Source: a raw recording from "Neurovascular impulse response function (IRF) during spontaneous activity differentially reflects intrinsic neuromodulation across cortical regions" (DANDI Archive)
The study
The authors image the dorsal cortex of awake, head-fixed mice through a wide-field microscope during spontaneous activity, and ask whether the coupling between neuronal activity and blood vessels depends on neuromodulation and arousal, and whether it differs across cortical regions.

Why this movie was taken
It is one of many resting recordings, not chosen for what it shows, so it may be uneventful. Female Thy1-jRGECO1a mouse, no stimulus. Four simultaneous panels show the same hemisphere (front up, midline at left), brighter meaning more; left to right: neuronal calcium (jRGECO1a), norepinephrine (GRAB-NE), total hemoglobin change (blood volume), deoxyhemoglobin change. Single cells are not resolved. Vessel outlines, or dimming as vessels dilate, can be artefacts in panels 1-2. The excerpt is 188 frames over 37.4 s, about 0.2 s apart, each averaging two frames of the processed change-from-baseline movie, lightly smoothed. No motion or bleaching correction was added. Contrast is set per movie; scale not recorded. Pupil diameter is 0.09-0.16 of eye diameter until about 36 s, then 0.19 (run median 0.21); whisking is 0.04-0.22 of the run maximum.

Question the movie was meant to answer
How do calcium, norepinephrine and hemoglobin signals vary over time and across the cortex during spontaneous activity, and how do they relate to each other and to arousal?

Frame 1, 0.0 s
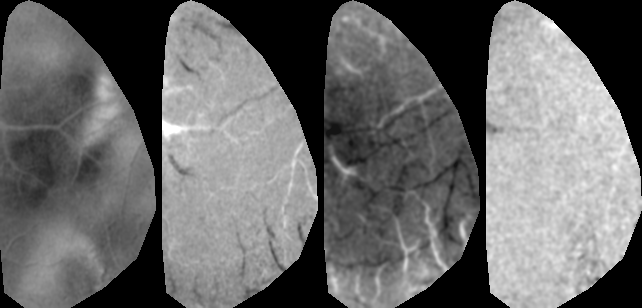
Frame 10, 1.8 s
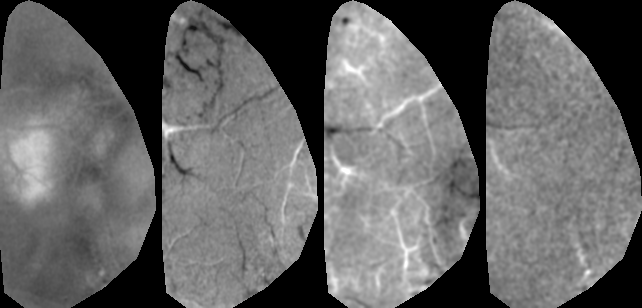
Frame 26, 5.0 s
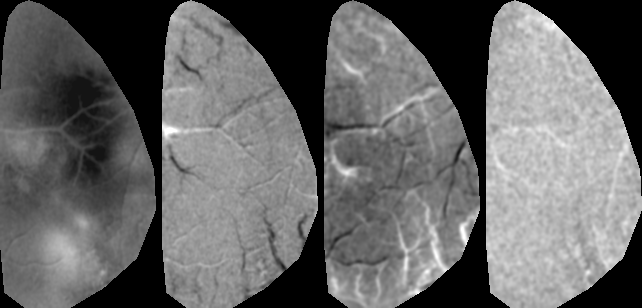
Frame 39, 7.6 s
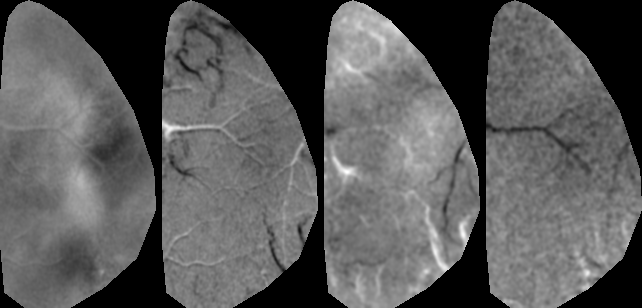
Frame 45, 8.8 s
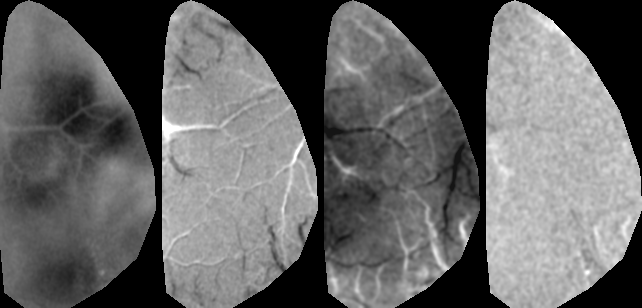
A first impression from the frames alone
A shared blood-volume swing every 2-5 s that average cortical calcium does not explain and that often starts before local firing. Seen: vessels fill and empty broadly, with low volume at 4.2, 8.4, 20.6 and 25.4 s and high volume at 2.0, 12.4, 18.0, 24.0 and 35.2 s. The steep fall to 25.4 s begins before the broad sensorimotor burst, and volume refills by 33.0-33.4 s over silent neurons. From the notes: this component carries about two thirds of the volume variance and hemisphere-average calcium does not account for it. Delayed deoxyhemoglobin washout argues for real flow. Inference: possible drivers are small movements, respiration, blood pressure, autonomic tone or unimaged neurons. Heartbeat aliased by the frame rate is less likely but should be excluded. The irregular 1.8-4.8 s spacing is faster than classical vasomotion.

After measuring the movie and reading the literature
Cortical blood swings that average firing predicts poorly
In a quiet, small-pupilled mouse the blood volume of the whole imaged hemisphere rises and falls together every 2-5 seconds, as in all six clips examined, and the average firing of the preceding seconds predicts it poorly in five of them; the idea that the swing usually starts before firing did not hold up when single swings were counted.

First, what failed or could not be tested. The driver cannot be identified: breathing, heartbeat, pressure, faster imaging and the other hemisphere are not available here. And the claim that the swing often starts before firing is not upheld. Around 26 steep volume changes, mean calcium moved the same way afterwards in 12 (p=0.76), and no clip of six shows an event-by-event lead.

The swing itself is real. Blood volume across the imaged hemisphere rises and falls almost together every 1.8-5.0 s, one time course carrying 67% of the variance; all six clips, from three or four mice, show it. Volume changes are largest on artery-like branches and deoxyhemoglobin changes on the large vein, following by about 0.6 s, as real flow would. Image motion is near 0.1 pixel.

Could the processing make it? Averaging a hemisphere favours shared signals, but separate regions agree (median r=0.79). Ten-hertz sampling can fold a heartbeat into this band, and one clip cannot exclude that; six of six, with deoxyhemoglobin larger than total, make it unlikely. The filter matters: the average lead of blood volume over calcium is r=0.40 filtered, 0.18 unfiltered (p=0.095). The excerpt matters too: 0.19 in the first half, 0.57 in the second. With the main filter it is significant in three of six clips, from two mice, and residual absorption in the calcium panel remains a partial rival.

Mean calcium of the preceding four seconds predicts the swing poorly in five of six clips (R2 at or below 0.11). The exception, rec_16124003, behaves in textbook fashion and shows that the test can succeed. Short clips have little power, and six calcium components do better (0.21 here, 0.45 in rec_16124039). After removing the shared component, regional calcium precedes regional volume by 1.0-1.2 s in six of six clips. Local coupling is therefore intact. A hemoglobin-stripped calcium residue also precedes shared volume in six of six, suggesting a neuronal share.

On this time scale the norepinephrine panel is nearly an inverted copy of blood volume at zero lag (r=-0.95), locally too; I infer residual absorption, not vasoconstriction.

Whisking coincides with volume in this mouse (r=0.60 and 0.51) but not significantly in the others. Systemic or state-linked drive is an inference. Weak awake coupling and fidgeting-driven resting hemodynamics are published (PMC7758068). The record reports failing calcium kernels in high arousal; here they fail with small pupils. A new case of a known kind.

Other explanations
1) Ordinary neurovascular response to neuronal activity that the mean misses (inhibitory or nNOS cells, gamma power, subcortex, regional mixtures), about 30%. For: local coupling in 6/6; six calcium components reach R2 0.21 here, 0.45 in rec_16124039; no event-by-event vascular lead. Against: pooled regional kernels fail on the shared part, though 37 s clips have little power.
2) Hemoglobin absorption left in the calcium panel, about 10% as the source of the weak lead (HbR dips 0.6 s after HbT; global calcium against HbR r=-0.60 at zero lag). For: global coefficients -0.76 (HbO) and -1.59 (HbR) %/uM have the sign expected at 565 nm; the lab's methods paper describes correcting green fluorescence; the regional HbO coefficient is negative here (95% -0.83 to -0.53). Against: the regional HbR coefficient is 0.0 (95% -0.36 to 0.41), though rec_16124026 gives -0.68 to -0.30 and rec_16124021 -0.38 to -0.01; vessel-contrast coefficients are positive.
3) Norepinephrine constricting vessels, about 3% for this fast swing. The green panel mirrors HbT at zero lag, r=-0.95 (-0.77 to -0.96 in all movies), 92% explained by simultaneous HbO and HbR, coefficients about -1.4 and similar locally (-1.0, -1.1); norepinephrine >=0.4 s earlier gives R2 0.17 (0.44 in rec_16124021). Residual hemoglobin absorption is the simpler reading.
4) Heartbeat folded by 10 Hz sampling, <5%: simulations fold into this band in about 30% of cases per clip; all six clips show it, and HbR exceeds HbT. One clip alone cannot exclude it.
5) Brain motion, <3%.

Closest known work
Nearest opened: PMC7758068: awake neural-HbT correlation is weak or negative below 30 Hz, stronger in NREM; whisking and fidgeting are called the primary drivers of awake resting signals. Same: weak awake coupling. Differs: LFP, slower signals, no cortex-wide calcium. It cites Winder et al. 2017, 'Weak correlations between hemodynamic signals and ongoing neural activity during the resting state', probably closest of all; no open copy found, not read.
PMC6893036 (opened): in awake mice at rest, breathing-rate changes over seconds track cortical oxygenation, independently of neural activity by partial coherence. Differs: oxygen and locomotion, no wide-field lag with calcium.
PMC10423917 (opened): awake LFP-hemodynamic correlation median 0.24; ~0.2 Hz hemodynamic oscillation decoupled from LFP after L-NAME. Same band; drug needed.
PMC10592480 (opened): jRGECO1a and HbT in awake mice, red-fluorescence correction, HbT low-passed at 0.25 Hz to remove heart and breathing contamination, which would cut much of this swing.
PMC11177117 (opened): lab's instrument paper; hemoglobin correction described for green fluorescence.
PMC5206542 (Ma 2016) and PMC7886622 (Drew 2020): tried, not in the open collection.
Left as new: only the side-by-side of an approximately 0.3 Hz hemisphere-wide swing with intact regional coupling.

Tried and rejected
Counting events: no lead in any clip. Splitting the clip: the lead is only in the second half. Vessel-contrast regression for calcium crosstalk gave small positive coefficients. Fast-band (>1.3 Hz) regression to isolate crosstalk was inconsistent between movies. Scaling a calcium correction from the norepinephrine coefficients turns the lead into a +0.8 s lag here (r 0.30); correcting with locally fitted coefficients instead raises the lead (r 0.61 at -0.4 s). Both inject hemoglobin signals into calcium, so neither is relied on. Calcium at later times also fails to predict HbT here (R2 -0.71 to -0.09), but does so in rec_16124039 (0.28). Regional kernels on 37 s are underpowered except in rec_16124003. Motion estimates of 2-8 px in some other movies, probably registration failures, were not examined. The heartbeat simulation cannot exclude folding in one clip.

